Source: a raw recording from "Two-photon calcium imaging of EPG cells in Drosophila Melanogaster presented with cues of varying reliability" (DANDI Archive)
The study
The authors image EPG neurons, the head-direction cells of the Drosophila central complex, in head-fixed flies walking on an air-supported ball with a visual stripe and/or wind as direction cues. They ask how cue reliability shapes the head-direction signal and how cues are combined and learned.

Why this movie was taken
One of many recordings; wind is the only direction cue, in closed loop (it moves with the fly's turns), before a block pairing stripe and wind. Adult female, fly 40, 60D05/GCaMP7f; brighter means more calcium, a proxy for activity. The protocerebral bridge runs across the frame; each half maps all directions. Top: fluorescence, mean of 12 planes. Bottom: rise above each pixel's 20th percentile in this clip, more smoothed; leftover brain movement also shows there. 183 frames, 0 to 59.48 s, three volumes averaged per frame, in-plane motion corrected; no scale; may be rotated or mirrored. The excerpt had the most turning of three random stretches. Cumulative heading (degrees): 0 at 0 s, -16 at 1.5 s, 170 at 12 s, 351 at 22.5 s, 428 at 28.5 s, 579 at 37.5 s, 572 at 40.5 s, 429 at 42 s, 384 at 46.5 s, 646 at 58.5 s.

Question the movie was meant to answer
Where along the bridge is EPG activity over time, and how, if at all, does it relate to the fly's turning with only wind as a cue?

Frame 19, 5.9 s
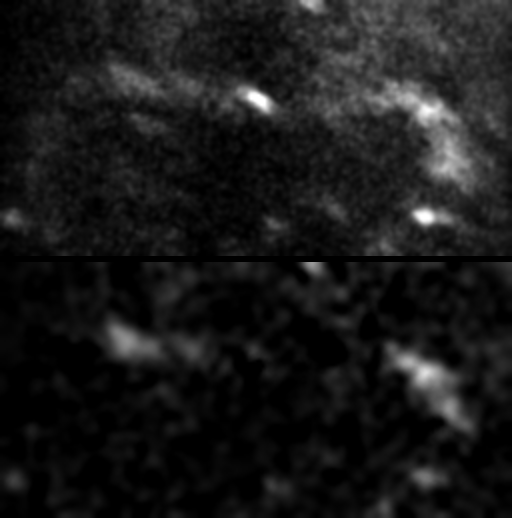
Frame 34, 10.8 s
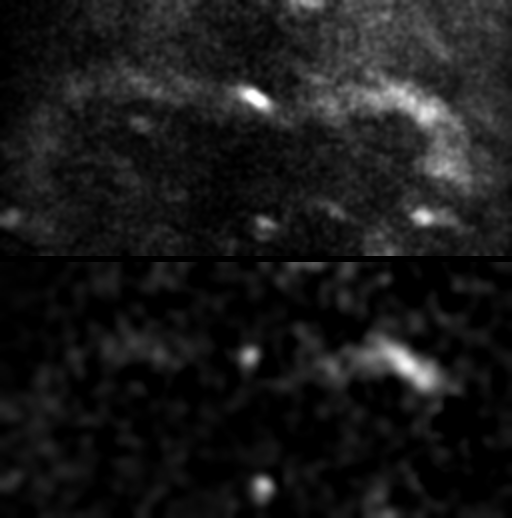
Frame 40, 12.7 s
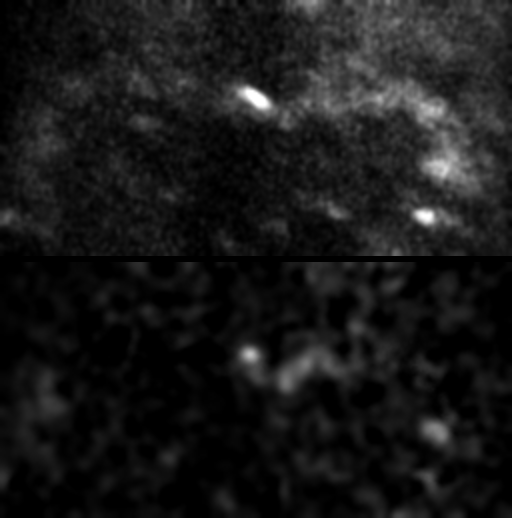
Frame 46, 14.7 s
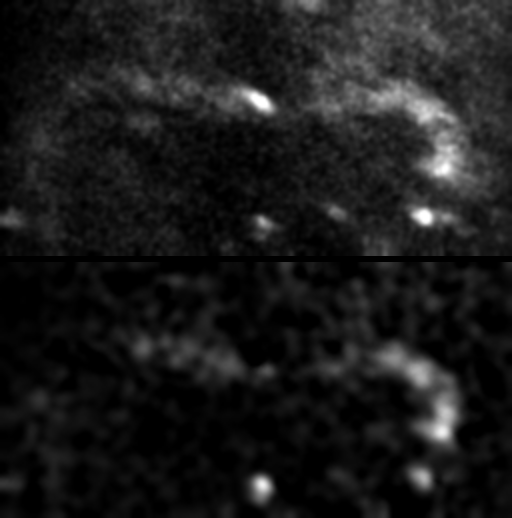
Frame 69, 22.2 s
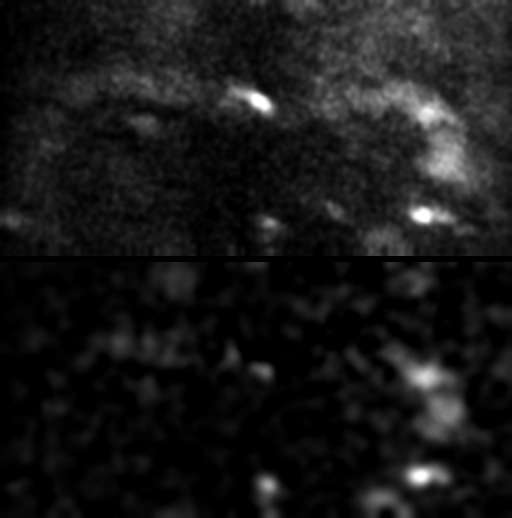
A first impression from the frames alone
The drifting offset may hide a repeatable but uneven heading map, with the bump leaving the lateral arm at similar headings each lap. Folding cumulative heading into 0-360 degrees puts similar headings near similar places. The lateral arm of the brighter half is active at about 51-142 (6-10.5 s), again near -9 to 90 (22.5-31 s), and near 70-96 (48-49.5 s). The bump leaves the arm near 145 (11 s), somewhere around 110-155 (31.7-34.3 s, interpolated from sparse samples) and near 100-115 (50.3-51 s). It reaches the tip near 215-220 (13.4 s), about 200-219 (36-37.6 s) and perhaps 240-255 (57 s, interpolated). The notes treat holds and jumps as changing gain and wandering offset. A stepwise map, long dwell on one arm and quick passage through the rest, would produce both without losing the anchor. Inference: wind input could be uneven over direction, or dwell sites could be built into the ring. Uneven GCaMP expression or glomerulus sampling could also mimic it. The tip at heading 0 at the start and the medial site during the reversal are exceptions.

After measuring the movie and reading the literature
Uneven compass map fails beyond two of four passes
In one minute from one fly, the compass signal stepped along the bridge in a similar way on two of four passes through the same headings, but a third forward pass and the backward turn broke the pattern, so a fixed uneven map was not shown and a wandering compass alignment is the simpler account.

The test that would settle this, the whole wind block with nozzle angle, cannot be run on this one-minute excerpt. What follows is one fly, one clip and four passes.

The fly's compass bump does not move smoothly. It rests on the lateral arm of the bridge, then shifts medially within seconds. The reader proposed a repeatable but uneven map: the same heading always gives the same bump place, with some headings stretched and others squeezed.

The raw description largely holds. The two halves agree and the steps survive four of four normalisations. Uneven brightness would misplace the bump by at most about 22 degrees, against shifts of over 100. On three of three forward passes the bump leaves the arm at headings 147, 121 and 102. It reaches the tip junction at similar headings on two of three; on the third only one half, under one normalisation, suggests it.

A fixed map needs one bump place per heading. Near heading 40 the phase is 243 and 240 on the first two passes, 128 on the backward turn and 178 on the third pass. Near heading 0 it is 357, then 255 a lap later. Trained on some passes and tested on the rest, a map errs by 74 degrees against 63 for a constant offset, losing in twelve of twelve versions without lag. Grouping of departures as tight as observed appears in 11% of shuffled surrogates.

Several measurements go the other way. Passes 1 and 2 do resemble each other, most clearly in the left half. If the bump is allowed to lag, the match strengthens; at the best lag it beats surrogates at p = 0.012 in the left half, 0.052 combined and 0.14 in the right. Forward passes together tip slightly towards a map at lags of 1.5-2 s, but not beyond chance (p = 0.35). Lag was chosen afterwards, and the bump follows turning best at 0-0.5 s. Two other flies favour a map over a constant, though their headings cluster.

My test is also weak here. With realistic sampling and large offset wander, a strong map wins in only 48% of simulations; a loss like the one seen occurs in about 10% with that map and 34% without.

The simplest account is a bump driven by turning, with variable gain and a wandering offset (about 70%). Its cause is untested. Such wander is known in darkness, is scored as encoding accuracy in the source paper, and a dedicated study in darkness saw no apparent sticky orientations. A strict map is not supported; a map under the wander remains possible.

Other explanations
1. Fixed uneven heading map, possibly beneath a wandering offset (about 18%). FOR: passes 1 and 2 (2 of 4), especially the left half and with lag. AGAINST: pass 3 and the reversal; held-out loss in 12 of 12 versions at zero lag; the map beats the constant in 0 of 12 versions for pass 1 vs 3 and 0 of 12 for pass 2 vs reversal. A strict map with no wander is close to excluded by offset differences of over 100 deg between pass 1 and the reversal. A map plus wander is not excluded.

2. Sticky sites fixed in the bridge, independent of heading (about 10%). FOR: phase histogram peaks near 20-60 and 220-260. AGAINST: during 42-46 s the bump passes gradually through phase 80-150, which it jumps elsewhere; the same fly's later clip has its main peak near 300-320. Dwell is confounded by where the fly dwelt. No dwell null was run.

3. Uneven expression, glomerulus sampling or averaging as the main cause (about 2%). A simulated bump through the measured brightness, gain and noise shows bias of at most 22 deg, against shifts of over 100 deg. Both halves shift together.

4. Lag or undershoot at the fast -143-deg turn. Seen: the bump moves less than the fly, then drifts on. This could excuse the reversal, but not pass 3.

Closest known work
Nearest opened: PMC11537979 (opened by keyword). It asks whether the fly bump drifts to stereotyped orientations, misses small turns, or moves at orientation-dependent speed; in darkness it reports no apparent signatures of discreteness in several flies. Same question as sticky sites; differs in darkness vs wind, ellipsoid body vs bridge, group data vs one clip. Left as new: only an unproven chance that wind imposes a direction-dependent map.

PMC12321575 (opened, source): same kind of data, offset variability as encoding accuracy; no map test in the passages read.

PMC5440168 (opened by keyword): EPG bump tracks heading in darkness with drift and larger low-frequency shifts. Same kind of wander; no wind.

PMC10060160 (abstract only): mouse HD drift and reorientation. PMC9286743 (abstract only): learned path integration with a quasi-continuous attractor.

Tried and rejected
Offset-map harmonics, leave-one-pass-out: worse than a constant for passes 1-2 (output partly truncated). Kernel maps pooled: lose 12 of 12 at zero lag. Pairwise: 25 of 72 wins. Free shift per pass: pass 1 to 2 gives 38 deg, the same as that pass's own constant at 39. Trimming pass 1 to 4.5-13.8 s narrows the forward loss (59.5 vs 55.5; left 55.6 vs 52.8) but does not reverse it.

Could the processing have made it? Projection, brightness and normalisation: at most 22-deg bias. Three-volume averaging, 1.5-s heading samples and calcium smoothing, simulated with no map: the map wins in 20-23%, so they rarely create one by this test. Excerpting matters most: the most-turning of three random stretches, with headings 20-220 revisited and the rest nearly once. Whether pass 1-2 similarity survives outside it is untestable here. The mean of 12 planes cannot be undone, so plane-specific effects are untested.

My first positive controls assumed little slow wander and were too optimistic; a check replaces them.

